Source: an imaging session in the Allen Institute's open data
# Waiting, nearing and stopping: motor cortex around a rewarded neuron that did not improve

For 21 minutes, one neuron in a mouse's motor cortex controlled a water port. Every trial in which the neuron burst ended in a drink, yet it burst no more often at the end than at the start. The link was also leaky. The port crept forward when the neuron was quiet, and almost a third of the rewards arrived without a burst.

The leak pulled apart events that usually come packed together: the burst, the port's approach and the water. Spread out in time, the stages of a trial turned out to engage different cells. One neuron fired repeatedly in the fruitless waits and fell silent for every drink. Another fired hardest on trials when the port stalled one step short of paying out. A third fired a fifth of a second after the last lick.

## The circuit and the task

Layer 2/3 of primary motor cortex receives input from sensory cortex and thalamus. Its excitatory neurons connect to one another and to the deeper cells that carry commands out of the cortex. A brain-computer interface asks whether reward can single out one of these neurons. In this task it usually can. Across ten mice, the average activity of the chosen, or "conditioned", neuron roughly doubled within 40 trials while most surrounding cells changed little (Daie and colleagues, 2026, bioRxiv preprint).

Here a five-month-old male mouse sat head-fixed in a tube. Its excitatory neurons made the calcium indicator GCaMP6s, which brightens when a cell fires. Twenty-two hand-picked cells were followed at 19 frames per second, 125 micrometres deep, near the top of layer 2/3. One was the conditioned neuron. The other 21, called neighbours here, lay in the same field, about 0.8 mm across. Activity is given as the percentage by which a cell's fluorescence exceeded its baseline.

After several minutes of rest came 96 trials, the last cut short and counted as a miss. Once the conditioned neuron had been quiet for half a second, the port withdrew and a tone sounded. When the neuron's fluorescence then crossed a threshold, the port stepped closer, within about a tenth of a second. Nine steps, about 6 mm, within ten seconds made water available. The mouse's earlier training is not recorded, but it knew the port well: it collected all 46 rewards within a quarter of a second of the port's arrival.

This session had one addition. Between trials, a blue light came on for one to four seconds, typically 2.4. It began 2.3 seconds after the water, or as soon as a trial timed out, and imaging was lost while it shone and for about a second afterwards. The records do not say which cells, if any, had been made sensitive to it.

## One neuron, two routes to water

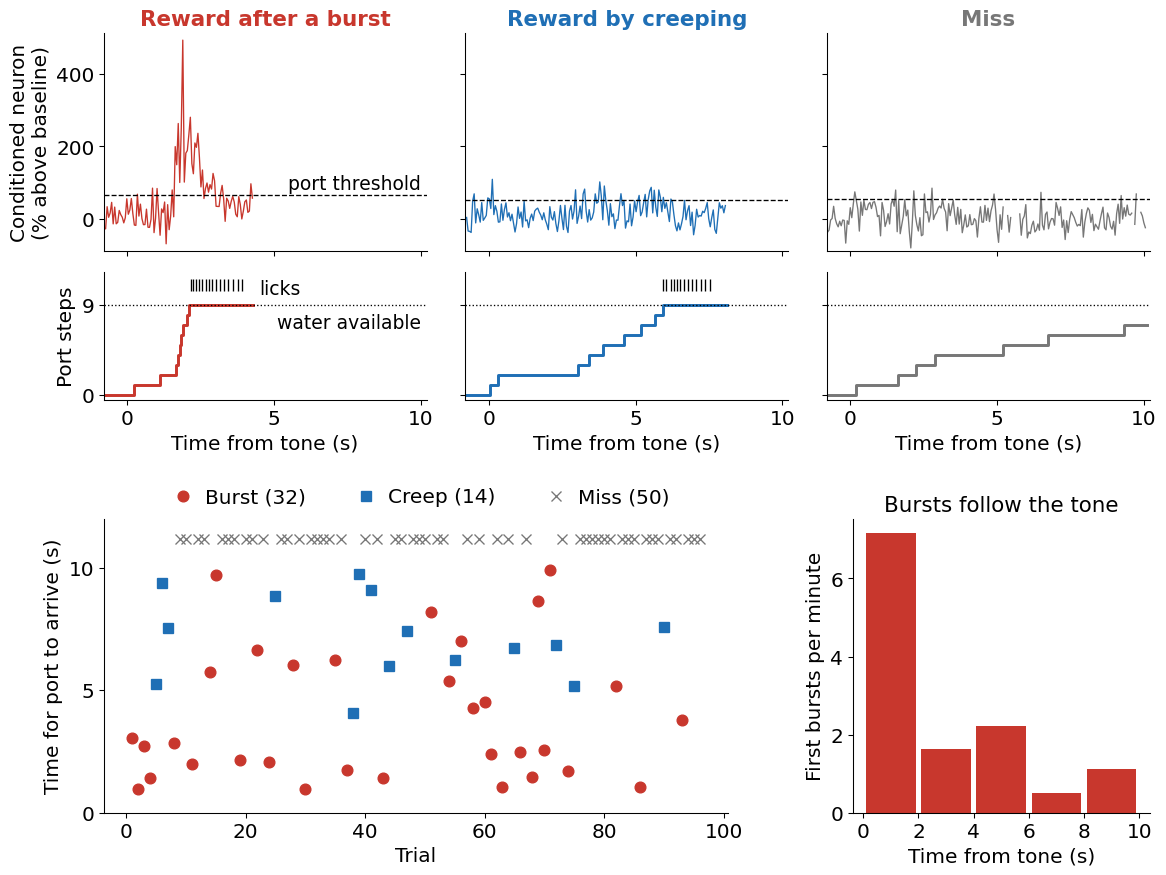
The top panels show the three kinds of trial. In 32 trials the conditioned neuron produced a burst, meaning a rise of at least about 60% averaged over half a second. The typical burst reached 145% and brought the port home 0.7 seconds after it began. All 32 of these trials were rewarded, and none of the 50 misses contained a burst.

The other 14 rewards, 30% of the total, came by creeping. The port advanced one isolated step at a time and arrived after a median of 7.1 seconds, against 2.8 seconds on burst trials. Stricter or looser definitions of a burst put the number of creeping rewards between 8 and 18. Even on misses the port typically made five of its nine steps.

Most of this creep was probably driven by noise in the measurement. The threshold lay only about two standard deviations of the frame-to-frame flicker above the cell's quiet level. On misses, 5% of frames crossed it, nearly always one frame at a time, which is too brief for a calcium signal. Of the steps on those trials, 78% closely followed a crossing, against 16% expected by chance.

The neuron may still have contributed. It was about 8% brighter on creeping trials than on misses, so a few unresolved spikes could have tipped the balance. Either way, a burst raised the chance of water from 22% to 100%, while the port's approach was often a poor report of what the cell was doing.

## The trial's start opens a two-second window for bursts

Twenty of the 32 bursts began within two seconds of the tone. Counting only the time in which a first burst was still possible, the neuron burst 7.2 times per minute in that window and 1.4 times per minute afterwards (p < 0.0001). The later rate resembles its rate at rest, although that estimate rests on just three bursts.

The bursts were not a consequence of drinking. Thirty of the 32 began before the tongue first touched the port, typically by 0.8 seconds. Nor were they part of a general surge. In their first 0.4 seconds the conditioned neuron averaged about 125% above baseline, while the median neighbour stayed within about 1% of its usual level.

One neighbour, the "start cell", rose on average from 7% to 40% in the second after the tone, and from 10% to 36% on misses. That average came from about a quarter of the trials, including 10 of the 50 misses. News of the trial's start could therefore reach this patch of cortex even when the conditioned neuron failed to answer. The start cell had a second role, reaching about 80% around the arrival of water. The 21 neighbours together, read just before the tone, could not predict an early burst (51% correct on held-out trials).

A likely explanation is that the tone or the withdrawing port triggers a brief input, perhaps tied to a movement or to alerting. That input would carry the conditioned neuron into a burst on only about one trial in five. The tendency was present from the outset, since each of the first four trials contained a burst. It may be native to the cell or left over from earlier training.

## Reward did not strengthen the bursts

The neuron burst on 16 trials in the first half of the session and 16 in the second. Burst size showed no trend (rank correlation with trial number, 0.08). Its participation waxed and waned, with 11, 5, 12 and 4 burst trials in successive quarters. The mouse won its first eight trials and then 43% of the remainder, even though the threshold was lowered slightly about a third of the way through.

The strong opening was partly luck or optics, as three of those eight wins were creeps. The neuron's baseline was brightest then and soon fell by about 15%, which would make a fixed threshold harder to reach. Dimming is unlikely to have hidden a gain in bursting, because bursts were judged against the cell's current baseline and most stood far above the noise. The mouse also kept collecting water promptly to the end.

Why the neuron did not improve is a guess, and there are two candidates. The first is the leak. If circuits learn by strengthening whatever activity precedes progress and reward, then hundreds of steps and 14 drinks unrelated to a burst would dilute the lesson.

The second is the blue light, which fell in the seconds after each outcome, when synapses might be changing. It left little trace once imaging resumed. After misses, the median cell differed by less than 1% before and after the light, and longer pulses did not change the odds of a burst on the next trial (correlation −0.02). Early bursts could still be a rebound from it, because the tone usually followed it by a fixed 2.2 seconds. They did persist, however, on 5 of the 15 trials delayed by half a second or more, against 14 of the other 80. Every interval between trials contained light, so an effect on learning cannot be tested. One session without improvement could also be ordinary variation.

## A cell that fires during the wait

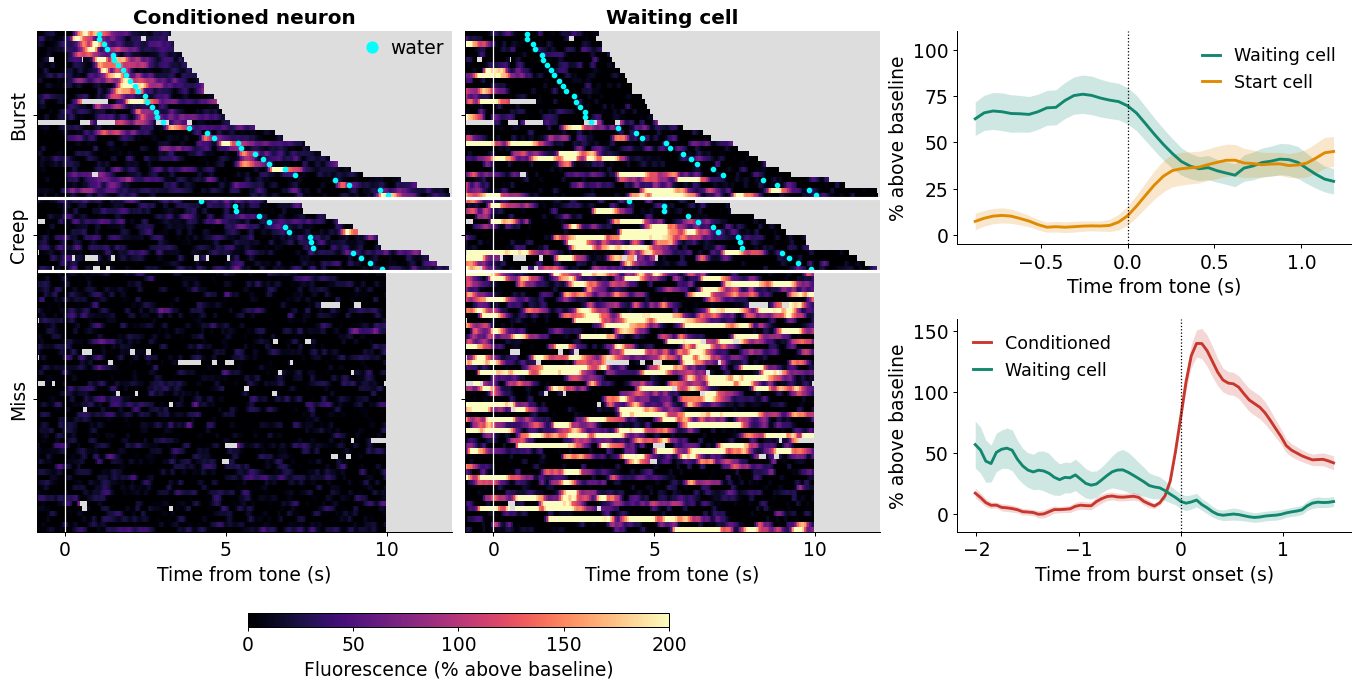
In the two maps, each row is a trial and grey marks time not shown or not imaged. The busiest neuron in the sample, the "waiting cell", filled the trials that the conditioned neuron left empty. It produced large calcium transients in 45 of the 50 misses, at about 12 per minute. In the two seconds after water it produced none in 46 rewards, where its waiting rate would have given about 18.

The cell was not counting down to reward. Its mean activity stayed between about 60% and 80% as the port crept from the first step to the seventh. The start of a trial halved its signal, from 69% to 36%, just as the start cell rose. On misses it recovered after about two seconds, which is also when the conditioned neuron's window closed.

It was quiet during the conditioned neuron's bursts too, at 8% against 53% at matching times in other trials. The quiet seemed to come first. In the second before a burst, the waiting cell stood at 29% against 63%. That lead is suggestive (p = 0.007), but it would not survive an allowance for having examined 21 cells. The cell also paused often on misses, and no burst followed.

One reading is that this neuron is inhibited when the mouse acts. There is a precedent in whisker motor cortex, where about half of layer 2/3 neurons reduce their firing as whisking begins (Sreenivasan and colleagues, 2016, Neuron). An input that excites the conditioned neuron could also recruit interneurons that silence the waiting cell. The mouse probably did move: during bursts, before any lick, the brain shifted by about 0.8 micrometres, against 0.3 during waits. The shift did not fake the burst, since similar shifts on misses left the conditioned neuron near 12%.

Stillness alone does not seem to drive the waiting cell, however. At rest it produced 38 transients in the first 3.7 minutes and only one in the remaining 2.8, when the brain was steadier. It may need the mouse to be alert as well as still, although neither posture nor arousal was measured.

## A cell for water that is almost within reach

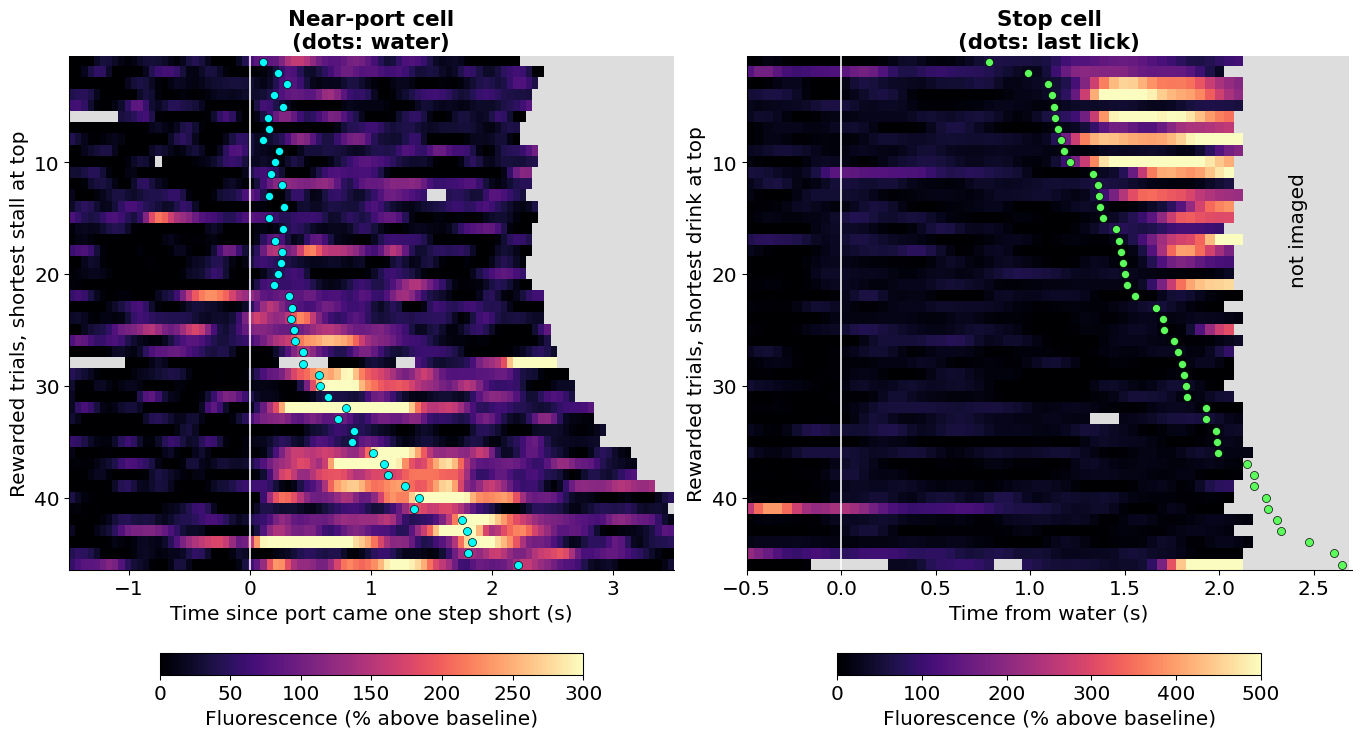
The port sometimes stalled at the eighth step, just close enough to touch but not yet paying out. On 16 rewarded trials this stall lasted more than half a second, and in 12 of them the mouse licked the dry port.

The neuron on the left, the "near-port cell", was most active on these trials. On trials without a burst it averaged under 20% at every port position through the seventh step. When the port stalled at the eighth, its average climbed past 100% within about 0.2 seconds. It averaged over 100% in 11 of the 16 stalls, but only 50% or less in three similar stalls on misses. The ninth step lifted it again, from about 140% to 220%. Around the moment of water it averaged 178% after a stall and 59% when the port swept straight in. Longer stalls gave larger responses (rank correlation 0.64), and this held within burst trials alone (0.45).

An average aligned to water would make this look like a reward cell. Yet on stalled trials it was already at about 150% in the half second before any water came, and it faded as drinking went on. Its rise also began before the first tongue contact, which typically followed the eighth step by 0.27 seconds.

It may reflect the effort of reaching for a barely attainable target, or the touch of the advancing port on the face. Expectation of water is a third possibility. Licks that fell short of the port went undetected, so the three cannot be separated.

## A cell that marks the end of the drink

The mouse licked about seven times per second and stopped a median of 1.7 seconds after the water. The neuron on the right, the "stop cell", stayed nearly silent through the licking and then produced very large transients, typically 450% above baseline.

These began anywhere from 1.2 to 2.0 seconds after the water, but most kept close time with the last lick. The median delay was 0.22 seconds, with the middle half between 0.16 and 0.25, though the light would have hidden late responses. The cell fired after 17 of the 24 drinks that ended at least 0.4 seconds before imaging was lost, against 1 of the 10 still under way (p = 0.002) and 1 of the 12 in between. So it follows the behaviour more closely than it follows the time since reward.

The cell did not mark every pause. Of nine breaks in dry licking, only one drew a large response. Its signal began to climb about when the next lick was due, and the indicator lags the spikes, so a part in stopping cannot be excluded. But it showed none of the ramping seen in cerebellar Purkinje cells before a licking bout ends (Gaffield and colleagues, 2022, eLife). The stop cell more plausibly belongs to whatever comes next, such as swallowing, closing the jaw or shifting the paws. It could also be rebounding from inhibition that lasted through the drink.

## Drinking lights up the whole field

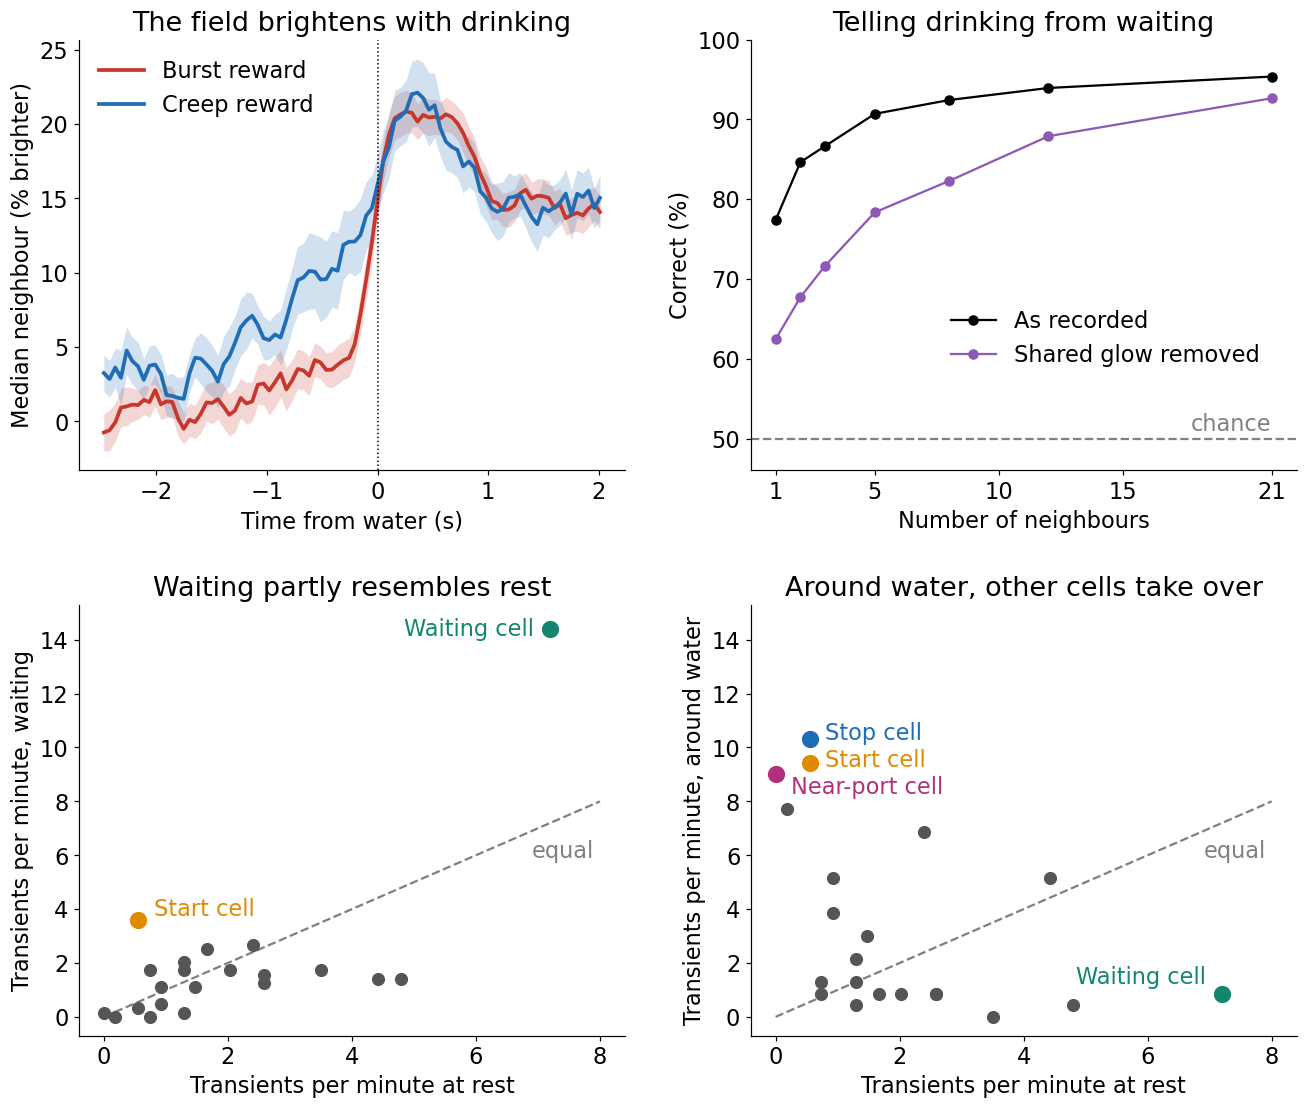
Beneath these individual patterns lay a broad one. In the first second of drinking, 19 of the 21 neighbours brightened significantly. Over two seconds the median neighbour rose by 17% after both burst and creeping rewards (top left). The size of this response was thus indifferent to whether the conditioned neuron had earned the water. It started earlier on creeping trials, as the dry licking did.

Much of this shared glow probably comes from neuropil, the mesh of axons and dendrites whose light mixes with that of each cell body. With the shared part removed, only about nine neighbours still rose. Brain movement is an unlikely source. The tissue shifted by about half a micrometre on average during drinking, and similar shifts during waiting produced no such brightening. Movement, sampled about once a second, also explained less than a tenth of the variation in the conditioned, waiting, near-port and stop cells.

The glow makes drinking easy to detect (top right). On held-out trials, one second of signal from a random neighbour distinguished drinking from waiting 77% of the time. Three neighbours reached 87% and all 21 reached 95%. Without the glow, those figures were 62%, 72% and 93%. A widespread input related to licking, reward or arousal seems to reach this layer.

## Getting water changes which cells are active

The neighbours produced about as many transients in the task as at rest, 2.1 against 1.9 per cell per minute. Over the whole task, a cell's rank in activity bore no evident relation to its rank at rest (correlation 0.01), although the ranking held between the two halves of rest (0.76) and of the task (0.59).

That near-zero correlation blends two opposite patterns. While the mouse waited on misses, the resting order partly survived (0.47, bottom left), with the waiting cell on top in both. From a second before water to two seconds after, the order tended to reverse (−0.63, bottom right) and the average rate rose to 3.4 per minute. The start, near-port and stop cells went from less than one transient per minute at rest to nine or ten.

Inputs tied to the port and to licking probably recruit cells that are otherwise nearly silent, and local inhibition may quieten those busy at rest. Elapsed time cannot explain the contrast, because waits and drinks alternated throughout the task.

## What this session adds

On average, the cells took their turns in a recognisable order. At the tone, the start cell rose and the waiting cell dimmed. On a third of trials the conditioned neuron burst, a median of 1.2 seconds in. The near-port cell fired as the port came within reach, the field brightened with licking, and the stop cell fired just after the last lick.

Each of these roles rests on a single hand-picked neuron in one mouse, so the session shows that such cells exist without showing how common they are. It also shows that a neuron can sit in a richly task-engaged circuit, be rewarded in every trial in which it bursts, and still not burst more. Whether the unearned rewards or the light stood in the way would take sessions without each of them to decide.

